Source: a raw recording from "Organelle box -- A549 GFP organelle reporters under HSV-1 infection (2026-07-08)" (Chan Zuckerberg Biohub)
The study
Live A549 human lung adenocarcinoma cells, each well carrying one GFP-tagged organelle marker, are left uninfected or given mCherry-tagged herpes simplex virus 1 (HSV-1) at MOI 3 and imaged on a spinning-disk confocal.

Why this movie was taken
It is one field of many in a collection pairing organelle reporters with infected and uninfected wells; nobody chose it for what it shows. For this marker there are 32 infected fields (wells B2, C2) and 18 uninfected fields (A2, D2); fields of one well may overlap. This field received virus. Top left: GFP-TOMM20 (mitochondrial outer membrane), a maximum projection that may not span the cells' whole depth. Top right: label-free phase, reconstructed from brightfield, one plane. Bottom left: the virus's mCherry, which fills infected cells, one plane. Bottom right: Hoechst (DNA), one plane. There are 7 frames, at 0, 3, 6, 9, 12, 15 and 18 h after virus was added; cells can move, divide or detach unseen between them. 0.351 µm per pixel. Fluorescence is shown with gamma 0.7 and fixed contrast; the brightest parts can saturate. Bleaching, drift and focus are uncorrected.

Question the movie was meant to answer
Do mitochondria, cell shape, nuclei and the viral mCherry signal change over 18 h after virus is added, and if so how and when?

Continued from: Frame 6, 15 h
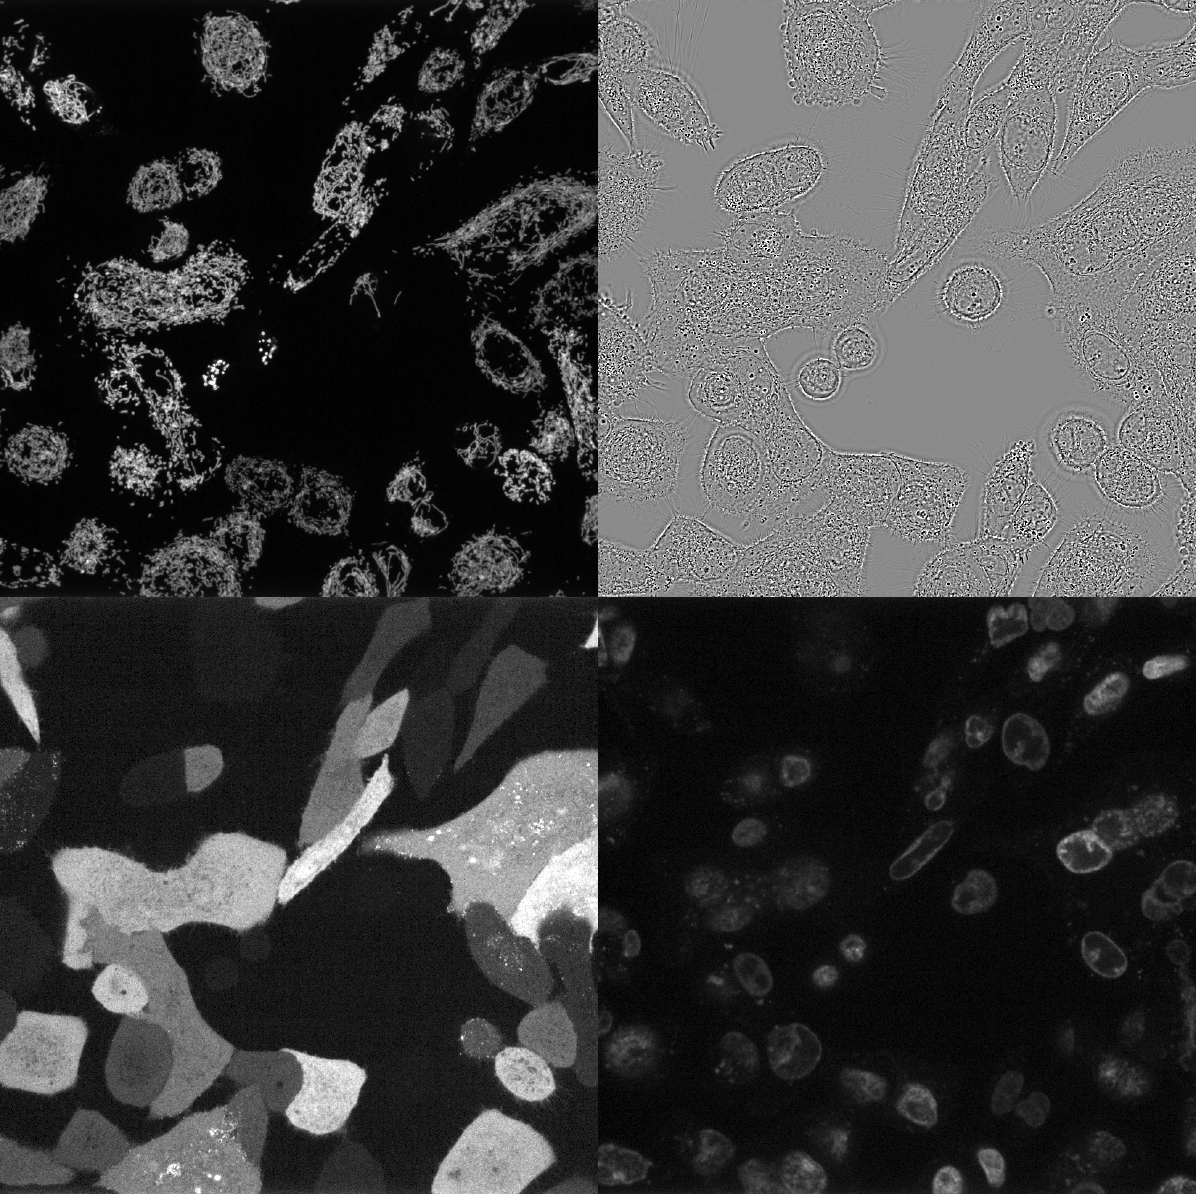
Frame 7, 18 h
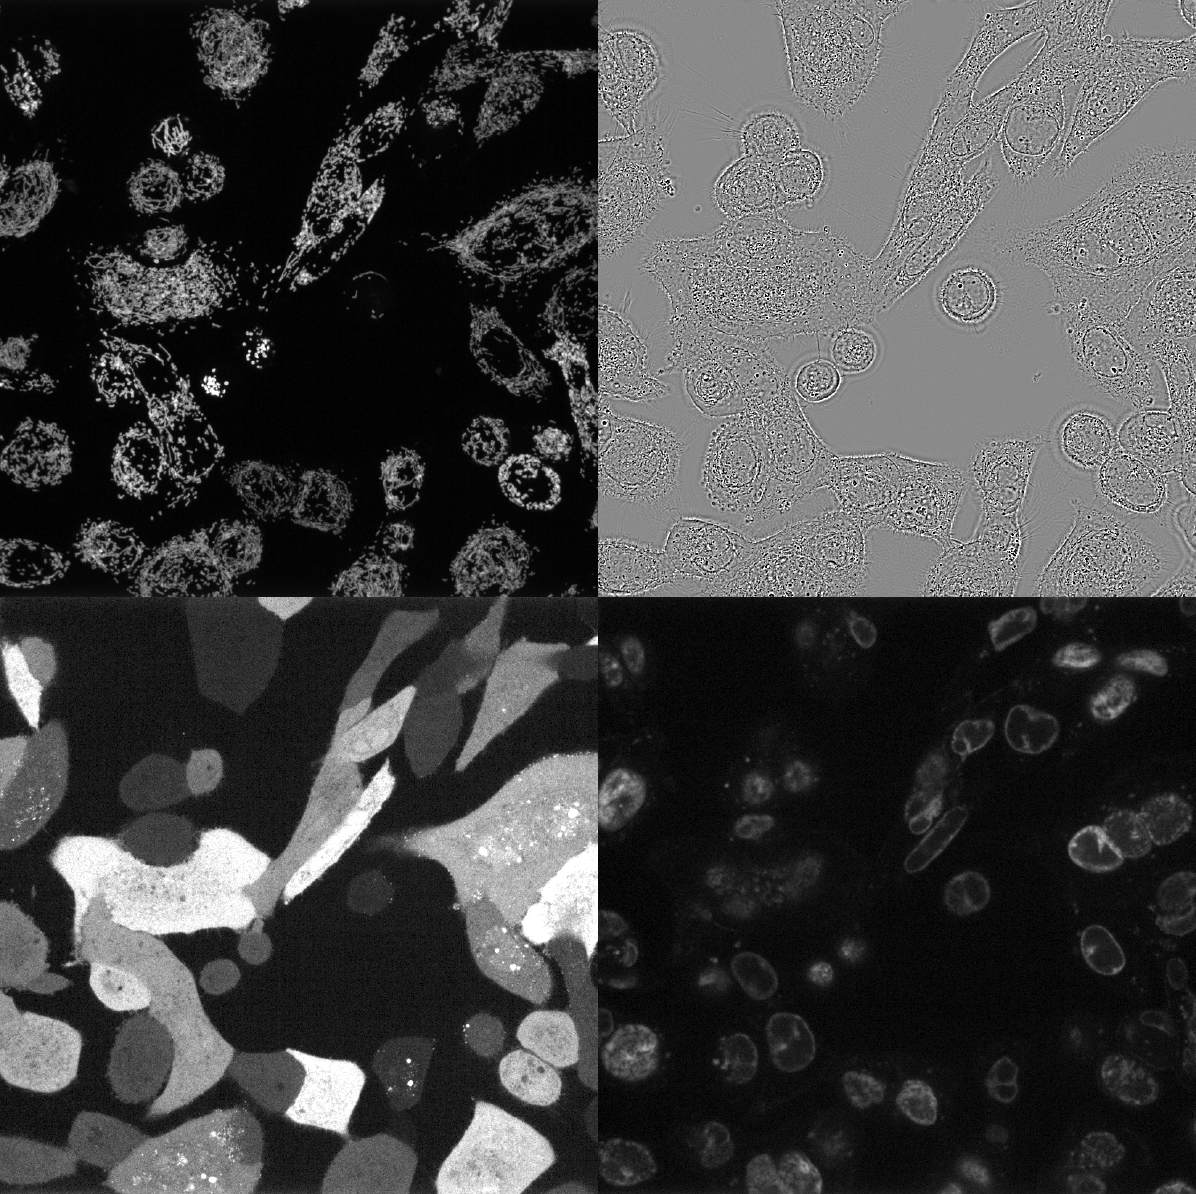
Viral expression has now reached almost every cell, including the late ones. The broad upper cell and the cell nestled in the notch of the two-lobed body are clearly mCherry-positive, and the rounded pair and the rounded cell in the gap are brighter, so stress alone no longer explains them. In the gap cell the TOMM20 network has shrunk to a faint arc, suggesting mitochondrial loss or reduced GFP-TOMM20, although a tall, rounded cell may hold mitochondria outside the projected depth. A compact rounded cell newly beside the upper pair remains negative or nearly so.

Mitochondria are breaking up across most of the sheet, with more free ends than at any earlier time. The two-lobed body has drawn short rods into one central mass. The strongly positive lower-right cell, already punctate, now holds its fragments in a ring, and the dim rounded cell beside it has turned from threads to puncta. The brightest cells are the most fragmented on average, but dim cells match moderately bright ones and the large right-hand cell keeps tubules, so fragmentation follows reporter level only loosely. Its neighbour's mCherry puncta have become larger, consistent with lysosomal build-up.

Chromatin-rimmed nuclei persist, fitting continued viral replication. Most cells remain attached and many spread, so infection has not produced widespread lysis by 18 h.

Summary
HSV-1 is known to deliver its genome to the nucleus, express genes in a cascade and build DNA replication compartments that displace host chromatin. This A549 sheet ran that programme asynchronously. At 0–3 h cells divided and showed no mCherry, while TOMM20-labelled mitochondria went from clumped rods to long tubules. At 6 h two cells were faintly mCherry-positive, one with chromatin drawn into a nuclear rim. By 9 h about a quarter of cells were positive at very different levels; positive and negative cells alike contracted, and mitochondria were at their most continuous. At 12 h about half were positive, rimmed nuclei were common, some neighbours had probably fused, and mitochondria began to shorten. By 15–18 h almost every cell expressed mCherry and most networks were fragmented, though the large right-hand cell kept tubules. A few cells rounded, but most stayed attached. Uneven viral dose, entry time and cell state probably explain the spread in timing; in HeLa cells, cell state predicted much of the variation in viral expression [PMC10374626].

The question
Yes, all four change, and comparison with three uninfected fields from two wells separates them from ordinary culture. Viral mCherry is absent at 0–3 h, in two cells at 6 h, about a quarter at 9 h, half at 12 h and nearly all by 15–18 h. Nuclei change from textured interiors to chromatin rims, in one clear case at 6 h and many at 12–18 h, although focus blurs some; uninfected nuclei stay textured. Cell shape changes from a flat sheet through contraction at 6–9 h to mixed spreading, rounding and probable fusion, while uninfected cells spread, still divide and fill or nearly fill their gaps. Mitochondria change in two phases: free ends per network length fall by about a fifth from 0 to 9 h, then rise by nearly half to 18 h. Two other infected fields repeat this, and uninfected fields show only slight drift. Other work reports both elongation at 8–12 h [PMC11045090] and fragmentation at 18 h [PMC8609356], in different cells. The changes therefore belong to the infected wells; whether viral genes or the cells' response drives each phase is not shown.

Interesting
1. Infected neighbours probably fuse. Between 9 and 12 h the broad positive cell joins an mCherry-negative neighbour, giving at least three nuclei in one evenly labelled body, and one of the small pair joins the cell below it; between 12 and 15 h a rounded and an elongated cell merge. Sharp mCherry steps persist at other borders. Close overlap is an alternative, and some cells were already binucleate. Confidence is moderate. Mixing differently labelled cells, with a membrane marker and a fusion-defective virus, would test it.

2. The rounded cell in the gap loses most of its TOMM20 signal, by more than half from 9 to 12 h and to about a tenth of the rest by 18 h, while keeping a nucleus. The loss starts before mCherry is detectable at 15 h. Mitophagy, reporter loss, dying or mitochondria outside the projected depth are possible. A second mitochondrial marker, a membrane-potential dye, a viability dye and full-depth imaging would separate these.

3. mCherry puncta grow in number, and in some cells in size, from 9 to 18 h, but not in equally bright neighbours. Lysosomal build-up is plausible, with moderate confidence; viral assembly sites are an alternative. LysoTracker, lysosomal inhibitors and capsid staining would distinguish them.

